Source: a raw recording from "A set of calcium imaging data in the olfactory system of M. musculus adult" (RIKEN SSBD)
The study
A collection of in vivo two-photon GCaMP recordings from the adult mouse olfactory system (sensory neurons, their axon terminals in glomeruli, and mitral/tufted cells), made to compare activity during nasal airflow and during odors at several dilutions. This is one recording of many, not chosen for what it shows.

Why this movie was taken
It is a guaiacol 1:1000 trial with continuous nasal airflow; sibling trials use acetophenone 1:100 or periodic airflow (one artificial sniff per 0.6 s). Odor, dilution, airflow and target (mitral/tufted dendrites in glomeruli) are inferred from labels or context. GCaMP brightens when calcium rises; the variant is not recorded. Both panels show the same 509 x 24 µm strip. Top: fluorescence in gray. Bottom: dF/F against the mean of 47-52 s; black no change, red, yellow, white increasing rises, blue and cyan falls. 207 frames, 0.106 s apart, each the mean of 3 scans, cover 47.0-68.8 s of a 76 s recording. Stimulus times are not recorded; odor onset near 54 s is only inferred from other trials, and the odor may be pulsed. dF/F is blurred by 4 µm; motion and bleaching are not corrected.

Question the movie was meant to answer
Does the signal along the strip change around the presumed odor period under continuous airflow, and if so where, when and in which direction?

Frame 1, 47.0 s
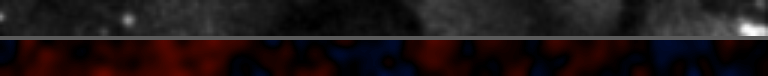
The strip probably crosses several glomeruli of the olfactory bulb, where sensory axons expressing the same odorant receptor converge on the dendritic tufts of mitral and tufted cells. In those tufts, sensory glutamate and dendritic spikes raise calcium, while periglomerular and short-axon cells restrain them, so an odor can excite one glomerulus and suppress its neighbor. GCaMP, inferred to be in the mitral/tufted dendrites, reports that calcium. Continuous airflow removes the rhythm of sniffing, although flow itself can drive some sensory neurons mechanically, as other work shows. The trial asks what guaiacol adds to that steady drive.

For now the tufts appear to be at baseline, about 7 s before the presumed odor. Diffuse neuropil forms broad patches separated by dark gaps, perhaps glomerular borders or vessels, and a few compact bright spots could be cell bodies or thick dendrites. Resting brightness mixes GCaMP expression with calcium, so the brightest structure need not be the most active. The dF/F is weak and mixed: slightly raised through much of the neuropil before the wide gap, patchier beyond it. Since this moment lies inside the reference window, these differences may be spontaneous activity, noise, slow drift or bleaching, and one frame cannot separate them.

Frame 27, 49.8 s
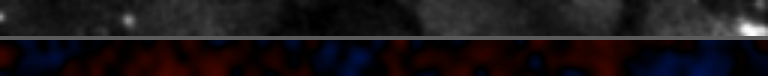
The tufts remain at baseline: their calcium wavers weakly around the mean, with no sustained rise or fall. The neuropil before the wide gap is raised until about 47.5 s, hovers mostly just below its mean from 47.6 to 49.0 s, rises by about 9% at 49.1-49.3 s and is still slightly raised at 49.8 s. That reversal makes steady bleaching or one-way drift a poor explanation for the raised signal noted at 47.0 s.

The dips and rises extend over tens of micrometers, wider than the blur, so they are probably not only pixel noise. Neuropil just past the wide gap has its two largest rises at nearly the same times, near 47.4 and 49.3 s, but otherwise follows loosely. The patch beyond the narrow gap behaves independently: it rises by about 6% at 48.2 and 49.1 s, dips by 7% between them and is slightly low at 49.8 s. Glomeruli with separate receptor inputs could fluctuate independently like this, through spontaneous or airflow-driven sensory firing and local inhibition. Small tissue movements could do the same, and the raw fluorescence barely changes. Any guaiacol response must exceed or outlast this flicker.

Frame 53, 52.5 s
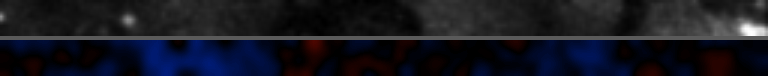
The tufts are still at baseline, and no glomerular patch holds a rise or fall. Calcium in the neuropil before the wide gap is low at 50.7-51.0 s, slightly raised at 51.1 s, about 10% low at 51.7 s, slightly raised at 52.0 s and low again at 52.5 s. Most of these excursions last only one to three frames, and they come before the presumed odor, so none can be called suppression.

Just past the wide gap the neuropil is mostly raised at 50.2-50.7 s, then makes the deepest dip of the interval, about 13% at 51.3-51.4 s, jumps above its mean for one frame at 51.8 s and is mostly low afterward. The two sides are sometimes opposed and sometimes low together, as at 50.8-51.0 and 51.6 s. Such loose coupling argues against one brain-wide or laser fluctuation, and fits separate receptor inputs, local inhibition or noise; slight tissue movement could also contribute. The steady airflow imposes no regular rhythm on any patch.

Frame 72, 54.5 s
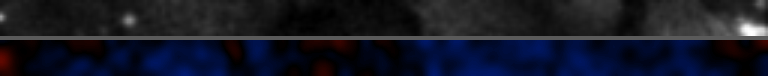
The tufts still show no guaiacol response: calcium keeps flickering in each patch, and no rise or fall lasts through the presumed onset near 54 s. The dip before the wide gap at 52.5 s was not the start of suppression, because that neuropil is near its mean by 53.1 s, slightly low at 53.6 s, raised at 53.9 s and low again at 54.5 s.

Just past the wide gap, the neuropil is low at 53.1-53.2 s and raised at 53.6 s, while the neuropil nearer the narrow gap jumps up at 53.2 s and is low at 53.6 s. The two may therefore belong to separate glomeruli. The patch beyond the narrow gap rises briefly at 53.2-53.3 s and again at 54.0-54.2 s, and these staggered, short rises look like independent fluctuation, not a shared odor onset.

From 54.3 to 54.5 s the brighter neuropil on both sides of the gap is low together by about 5-8%, while the dim far end and the gap itself stay at their means. Early inhibition could do this, but the depth is within the earlier flicker, and a slight focus or laser change could look similar; only its persistence would favor an odor effect.

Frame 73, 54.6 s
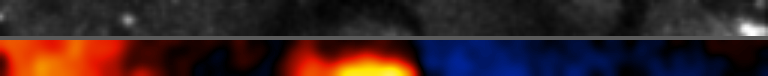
Mitral and tufted dendrites in two separate patches abruptly take up calcium, the first change far above the baseline flicker. Between 54.5 and 54.6 s, GCaMP rises at the end of the strip farthest before the wide gap, and more steeply inside the gap itself, where the raw signal also brightens. The neuropil between them stays near its mean. Such a fast, regional start near the presumed onset fits guaiacol-driven sensory glutamate exciting two glomeruli, although one frame cannot show persistence. The bright spots hold their positions, making a sideways tissue shift unlikely.

One correction: the wide gap is not merely a border or vessel; part of it holds responsive neuropil that is dim at rest, and this low baseline inflates its dF/F.

The response stops sharply at the gap's far edge, probably a glomerular boundary. Beyond it the neuropil remains low, but that dip was already present at 54.5 s, before the visible rise, so inhibition from these tufts is not established.

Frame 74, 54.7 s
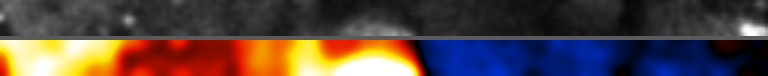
The excitation holds and spreads: within about 0.1 s, calcium climbs further in both active patches, and the dendrites between them join in. The neuropil inside the wide gap now also brightens visibly in the raw signal, so a one-frame flicker is unlikely. The intervening neuropil, near its mean at 54.6 s, is clearly raised, more strongly toward the gap than farther from it. So its earlier silence was a delay, not a lack of response. It may be another glomerulus with weaker or later guaiacol input, or dendrites recruited by local glutamate and coupled tufted cells. Out-of-focus light may add to the signal, especially where resting fluorescence is dim, but the abrupt stop at the gap's far edge argues against broad light spread as the whole cause.

Beyond that edge, the dip deepens as the excitation grows, from about 7% to 15% just past the gap and from 6% to 14% beside the narrow gap, slightly below anything in the baseline there. Opposite signs rule out a shared laser change and favor fast lateral inhibition from the newly active glomeruli, although a shallower dip was already present before the visible rise and this one is still brief.

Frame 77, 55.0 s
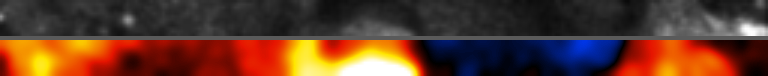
A third patch of mitral/tufted dendrites, beyond the narrow gap, is now excited, about 0.3 s after the first two. Its calcium is still slightly low at 54.8 s, rises above baseline at 54.9 s and climbs again by 55.0 s, when its raw GCaMP signal also brightens. The low signal there was therefore not lasting suppression. The rise stops at the narrow gap, so this is probably a separate glomerulus whose sensory neurons reach threshold later, or whose tufts first escape local inhibition.

The early responders diverge. Calcium inside the wide gap stays high, while the far-end patch and the intervening neuropil hold or peak at 54.8-54.9 s, then fall by 55.0 s. Feedback inhibition or brief, possibly pulsed, input could explain this partial decline.

Between the gaps, calcium remains low beside the narrow gap but partly recovers just past the wide gap. Local inhibition is plausible there, though earlier baseline dips lasted about as long.

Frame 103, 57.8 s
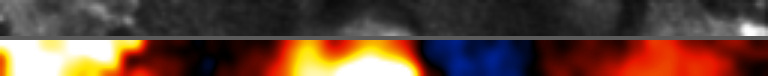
Guaiacol-associated excitation now comes as a regular train. The far-end mitral/tufted dendrites surge at 55.4, 56.0, 56.5, 57.2 and 57.8 s, one burst about every 0.6 s, each brightening the raw GCaMP signal and decaying most of the way before the next. The decline at 55.0 s was therefore the first trough, not adaptation. The patches showed no such rhythm before the response, so the steady airflow alone does not produce it; the odor is probably delivered in pulses. In other mouse work, mitral/tufted cells follow fluctuating odor pulses (PMC9145232).

Dendrites inside the wide gap pulse in the same train, but after the first burst they peak roughly 0.13 s later than the far end and lose only about half their raw signal between peaks. Slower or longer-lasting input could explain that lag and incomplete decay. The patch beyond the narrow gap instead peaks once near 55.2 s and declines slowly, from about 50% to 40%, with only a small ripple.

The intervening neuropil's main rise is confined to the first burst; afterward it ripples around its mean, with clear pulses only near the gap. Just past the gap, calcium weakly dips at each burst and recovers between bursts, compatible with inhibition recruited pulse by pulse. Beside the narrow gap, the early dip gives way to a modest rise.

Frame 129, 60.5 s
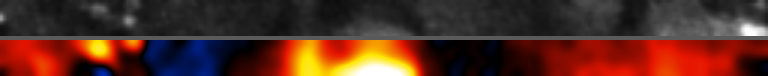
The pulsed excitation continues through its tenth burst. The far-end mitral/tufted dendrites surge at 58.3, 59.0, 59.6 and 60.1 s and are back in a trough by 60.5 s, with the raw GCaMP signal following. Their interval stays near 0.6 s and their peaks scarcely weaken, so the sensory neurons feeding this glomerulus adapt little over about 5 s of repeated input. A clock this steady fits pulsed odor delivery better than a cycle generated by bulbar excitation and inhibition.

Calcium inside the wide gap follows every burst, still roughly 0.13 s behind, with peaks at 58.5, 59.1, 59.7 and 60.3 s. The two glomeruli are thus locked to the same train with a fixed delay, probably set by receptor kinetics or local circuitry. The patch beyond the narrow gap keeps declining slowly, from about 40% to 30%, so its drive adapts or its initial excitation is decaying.

The intervening neuropil nearest the gap also pulses each time; farther away it dips slightly below its mean between bursts. Just past the gap, small dips tend to coincide with the bursts. Inhibition recruited by the active glomeruli could produce them, although their size is close to the baseline flicker. The neuropil beside the narrow gap is raised by 10-20%.

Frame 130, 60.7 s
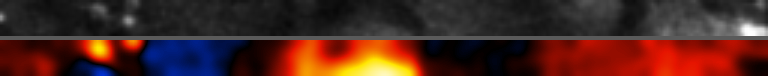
The next burst fails to appear. At the 0.6 s interval of the train, the far-end mitral/tufted dendrites should be rising again, but their calcium falls further within about 0.1 s, from 26% to 13%, below every trough between bursts. The absent upswing suggests that the pulsed sensory input has ended, because a deeper trough alone would already be reversing. Inside the wide gap the peak shrinks but stays well above baseline, as expected of dendrites whose calcium decays more slowly, and the patch beyond the narrow gap slips only slightly.

The intervening neuropil drops further below its mean, compatible with inhibition outlasting the drive. At the inner border of the far-end patch, a compact spot that lit up during the bursts stays bright while another nearby falls below its resting level. Nearby bright structures hold their positions to within about 0.2 micrometers, so displacement is unlikely; these could be juxtaglomerular cells or thick dendrites, one excited and one suppressed. Other work finds odor-excited and odor-inhibited juxtaglomerular neurons close together around a glomerulus (PMC3578271). Just past the gap, calcium stays near its mean without a clear rebound.

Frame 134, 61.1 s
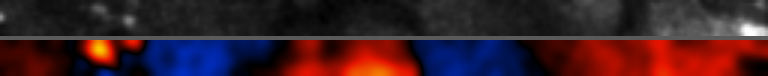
Calcium is now clearing from the mitral/tufted dendrites inside the wide gap: their GCaMP rise shrinks in every frame, fastest in the first 0.1 s and more slowly until 61.1 s, though it stays above baseline. With no further burst, this smooth decay suggests that pulsed calcium entry has stopped and that pumps and buffers are removing the remainder, with GCaMP unbinding adding delay. The far-end dendrites hold only a slight elevation, so their steep fall has ended without a new upswing.

The patch beyond the narrow gap eases only from about 27% to 25%. It never depended strongly on the bursts, so its slow decline passes through their end almost unchanged. Neuropil beside the near edge of the narrow gap stays raised by 14-19%, higher than during most of the train; release from inhibition recruited by the bursts could account for that.

Just past the wide gap, neuropil is slightly raised at 60.8-60.9 s, then turns low by 61.1 s. A dip of this size and length also occurs at rest, so it says little about inhibition from the gap.

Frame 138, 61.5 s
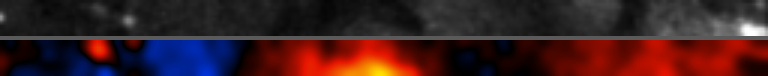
Mitral/tufted dendrites inside the wide gap take up a little calcium again. Their GCaMP rise bottoms out near 61.1 s at about 26% and reaches about 35% by 61.5 s, with slight raw brightening, so the decay described at 61.1 s was a partial trough, not the response clearing. The bump is less than a tenth of the earlier burst signal in the raw fluorescence. A trace of odor left in the airflow, or dendritic spiking as inhibition eases, could drive it.

The far-end dendrites do the opposite, losing their slight remaining elevation and reaching baseline by 61.3-61.5 s. This divergence makes another full odor pulse unlikely, though receptors with different sensitivities or local inhibition could separate the two. The patch beyond the narrow gap continues its slow decline to about 20%.

Just past the wide gap, the low calcium recovers to the mean by 61.3 s and is marginally raised at 61.4 s, as the gap itself rises, so inhibition from the gap is not evident here; spillover light or slight focus movement could mask it. The intervening neuropil's low signal weakens, then deepens again at 61.5 s, so it shows no sustained recovery.

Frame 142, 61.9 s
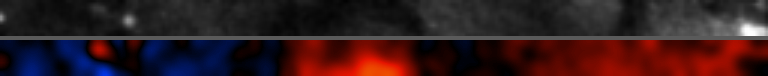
Mitral/tufted dendrites inside the wide gap lose calcium again, so the renewed uptake at 61.5 s was a brief upswing of about 0.4 s. Their GCaMP rise shrinks mostly by 61.7 s, then holds near 23%. That partial fall fits a small, short-lived input or local inhibition on top of a slowly decaying excitation, rather than the response ending.

Neuropil along the gap's near edge also loses its slight rise by 61.8-61.9 s, leaving activity more confined to the gap, as weaker drive or less spillover light would produce. The far-end dendrites slip steadily from baseline to about 5% below it. The intervening low signal becomes weaker and patchier, so its deepening at 61.5 s did not last. These small deficits after the bursts could be inhibition or after-hyperpolarization; slight focus drift would look similar so far.

Just past the gap, calcium only flickers within a few percent of its mean while the gap falls, so it gives no sign of inhibition from the gap. The patch beyond the narrow gap declines further, from about 20% to 15%, in its own slow course.

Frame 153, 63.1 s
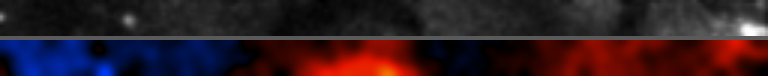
The far-end mitral/tufted dendrites have left their excited state: their calcium sinks smoothly from about 5% to 12% below baseline, including when neighboring neuropil recovers. At the train's 0.6 s interval, several bursts have now been skipped, so the pulses have stopped. Lingering inhibition, after-hyperpolarization or a drop in resting sensory firing could produce this deficit. Bleaching alone fits poorly, because the compact bright spot beside this patch keeps its brightness and position.

Dendrites inside the wide gap hold a steady remnant of about 20-25%, stronger in part of that glomerulus than elsewhere. The patch beyond the narrow gap declines to about 9%, while the neuropil along its near edge stays raised by about 14%. Residual odor at sensitive receptors or slow excitation within the tufts could maintain these remnants without further pulses.

The intervening neuropil and that just past the wide gap flicker largely together: low at 62.1 s, recovered at 62.3-62.5 s, lower at 62.7 s, recovered at 62.9 s and lower at 63.1 s. Shared inhibition could do this, but rapid matching swings on both sides suggest slight tissue movement or a laser change.

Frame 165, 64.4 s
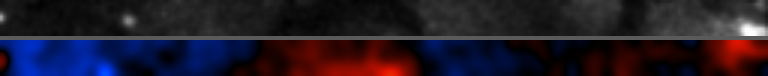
Guaiacol-associated excitation is contracting to smaller parts of the responsive glomeruli. Near the narrow gap, the rise in mitral/tufted dendritic calcium drops abruptly between 63.3 and 63.5 s, from about 16% to 3%, recovers only partly at 63.7 s and is almost gone by 64.4 s. The patch beyond fades more gradually: most of it is near baseline by 64.4 s, while dendrites beside the brightest structure stay raised by about 16%. Its decline is therefore not uniform, probably because weakening input now sustains only some dendrites, or because two differently driven groups lie there.

Inside the wide gap, calcium stays near 20% through 63.9 s and then steps down to about 14%, with its strongest part shrinking. Slow clearance of odor, fading sensory drive or decay of excitation within the tuft could explain this.

The far end stays about 13-15% below its mean with no new burst. The deficit is stable and confined to this once strongly driven patch, which favors suppression after the response over uniform bleaching, although focus could still contribute. Just past the wide gap, a broader dip at 64.4 s is too brief to call inhibition.

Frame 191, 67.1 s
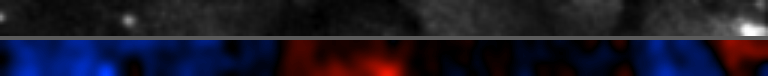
Excitation persists in only two places, while most of the patch beyond the narrow gap loses its response. Calcium in that patch is still marginally raised at 64.8 s, dips in part at 65.3 s, is broadly low by 66.2 s and about 9% low at 67.1 s. Dendrites beside the brightest structure stay raised throughout, easing from about 16% to 9%, which supports two differently driven groups. Yet a small fall persists on that structure's other side, so slight tissue displacement could sustain some of this rise.

Inside the wide gap, calcium declines slowly, averaging about 14% near 65 s and 10% by 67 s, with frame-to-frame flicker but no new pulse. Lingering odor or slow excitation within the tuft could maintain this remnant about 12 s after onset, nearly 7 s after the last burst.

The far end remains about 14% low without another burst, a steady deficit that outlasts the pulse train itself. Just past the wide gap, the 64.4 s dip reverses by 64.8 s, and later flicker shows no lasting inhibition.

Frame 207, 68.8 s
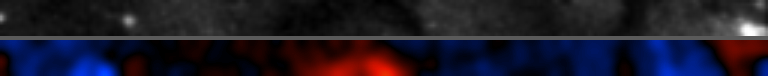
A faint calcium remnant in the wide-gap dendrites is the last sign of the early response, about 14 s after its visible onset. Their GCaMP rise flickers around 9%, dipping at 67.4 and 68.0-68.1 s and returning each time to 10-12%, with no further decline of note. It is less than a tenth of the earlier burst peaks in raw signal, so lingering odor or slow excitation within the tuft probably supplies only a little calcium, and slow movement or focus drift could add to so small a rise in dim neuropil.

The two other responders now sit below baseline. The far end has stayed low for roughly 7 s, still about 11% below its mean, and most of the patch beyond the narrow gap is about 9% low. Inhibition or after-hyperpolarization following excitation could do this. Uniform bleaching fits poorly, because the intervening neuropil recovers and is partly raised at 68.0 s and the compact bright spot near the far end is unchanged, but focus drift remains possible. The rise beside the brightest structure persists, now about 8%, with a small fall opposite, so displacement still cannot be excluded.

Just past the wide gap, calcium falls by about 11% at 67.8-68.0 s, then mostly recovers by 68.5 s, so no lasting suppression is established there. The intervening neuropil rises as that dip ends, so the matched flicker at 63.1 s was not a fixed relationship.

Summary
In olfactory bulb glomeruli, sensory axons sharing a receptor excite mitral/tufted dendrites, while local interneurons restrain them. GCaMP, inferred to be in those dendrites, reports their calcium. Until 54.5 s calcium only flickered around baseline. At 54.6 s it jumped in the far-end patch and inside the wide gap, with the neuropil between following within 0.1 s, while neuropil past the gap dipped by about 15%. The patch beyond the narrow gap joined at 54.9-55.0 s.

Excitation then came as ten bursts about 0.6 s apart. The far end pulsed from 54.8 to 60.1 s, nearly emptying of calcium between bursts. Wide-gap dendrites pulsed in the same train, about 0.13 s later after the first burst, and kept more calcium between bursts. The patch beyond the narrow gap peaked near 55.2 s and declined slowly to baseline by about 65 s, with only a small ripple. After the last burst the far end sank below baseline from 61.6 s and stayed about 10-15% low, and the patch beyond also ended below baseline. The wide gap kept a small remnant, about 9% at 68.8 s. Pulsed input probably set the rhythm; receptor properties, inhibition and adaptation probably set each patch's delay and decay.

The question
Answered for where, when and in which direction. Increases begin at 54.6 s at the far end and inside the wide gap and by 55.0 s beyond the narrow gap, far above the 47.0-54.5 s flicker. Decreases are brief past the wide gap at onset, weakly repeated with each burst, and lasting at the far end after the train. A repeat guaiacol trial shows the same train, onset dip and late far-end deficit. The deficit is absent after acetophenone under continuous airflow, so bleaching is an unlikely cause. Odor matters for the wide gap: its mean rise during the train is about 96% with guaiacol but 13% with acetophenone. The far end responds about equally to both, so it could be broadly tuned or sense something common to the stimulus pulses, such as pressure. Stimulus times and an odor-free trial are missing, so guaiacol is supported but not proven as the cause. Before the odor, calcium pulses with the periodic airflow in sibling trials but not here, so continuous airflow removes that resting rhythm.

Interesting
First, two glomeruli follow the same 0.6 s train with a fixed delay of about 0.13 s, although continuous airflow supplied no rhythm beforehand. This suggests that the odor itself was pulsed and that timing differs between glomeruli without a sniff cycle. In other mouse work, mitral/tufted cells follow odor pulses (PMC9145232). Confidence is high in the rhythm and delay, moderate in pulsed odor as the cause. Recorded valve times, a flow-only pulse control and imaging of sensory terminals would settle it.

Second, the far end stays below baseline for about 7 s after its bursts stop. Inhibition, after-hyperpolarization or reduced resting sensory firing could cause this. Confidence is fairly high that the deficit is real, because it repeats with guaiacol and is absent after acetophenone despite equally strong bursts; confidence in the mechanism is low. Imaging sensory terminals and blocking GABA receptors locally would separate the causes.

Third, at the inner border of the far end one compact spot brightens and outlasts the bursts, while another brightens at onset and then falls below rest. Nearby structures hold still, the pattern repeats in the second guaiacol trial, and after acetophenone the first spot brightens without the second falling. They could be juxtaglomerular cells or thick dendrites with opposite responses. Confidence is moderate that both changes are real activity, low on cell type. Volumetric imaging with a cell-type marker would decide.

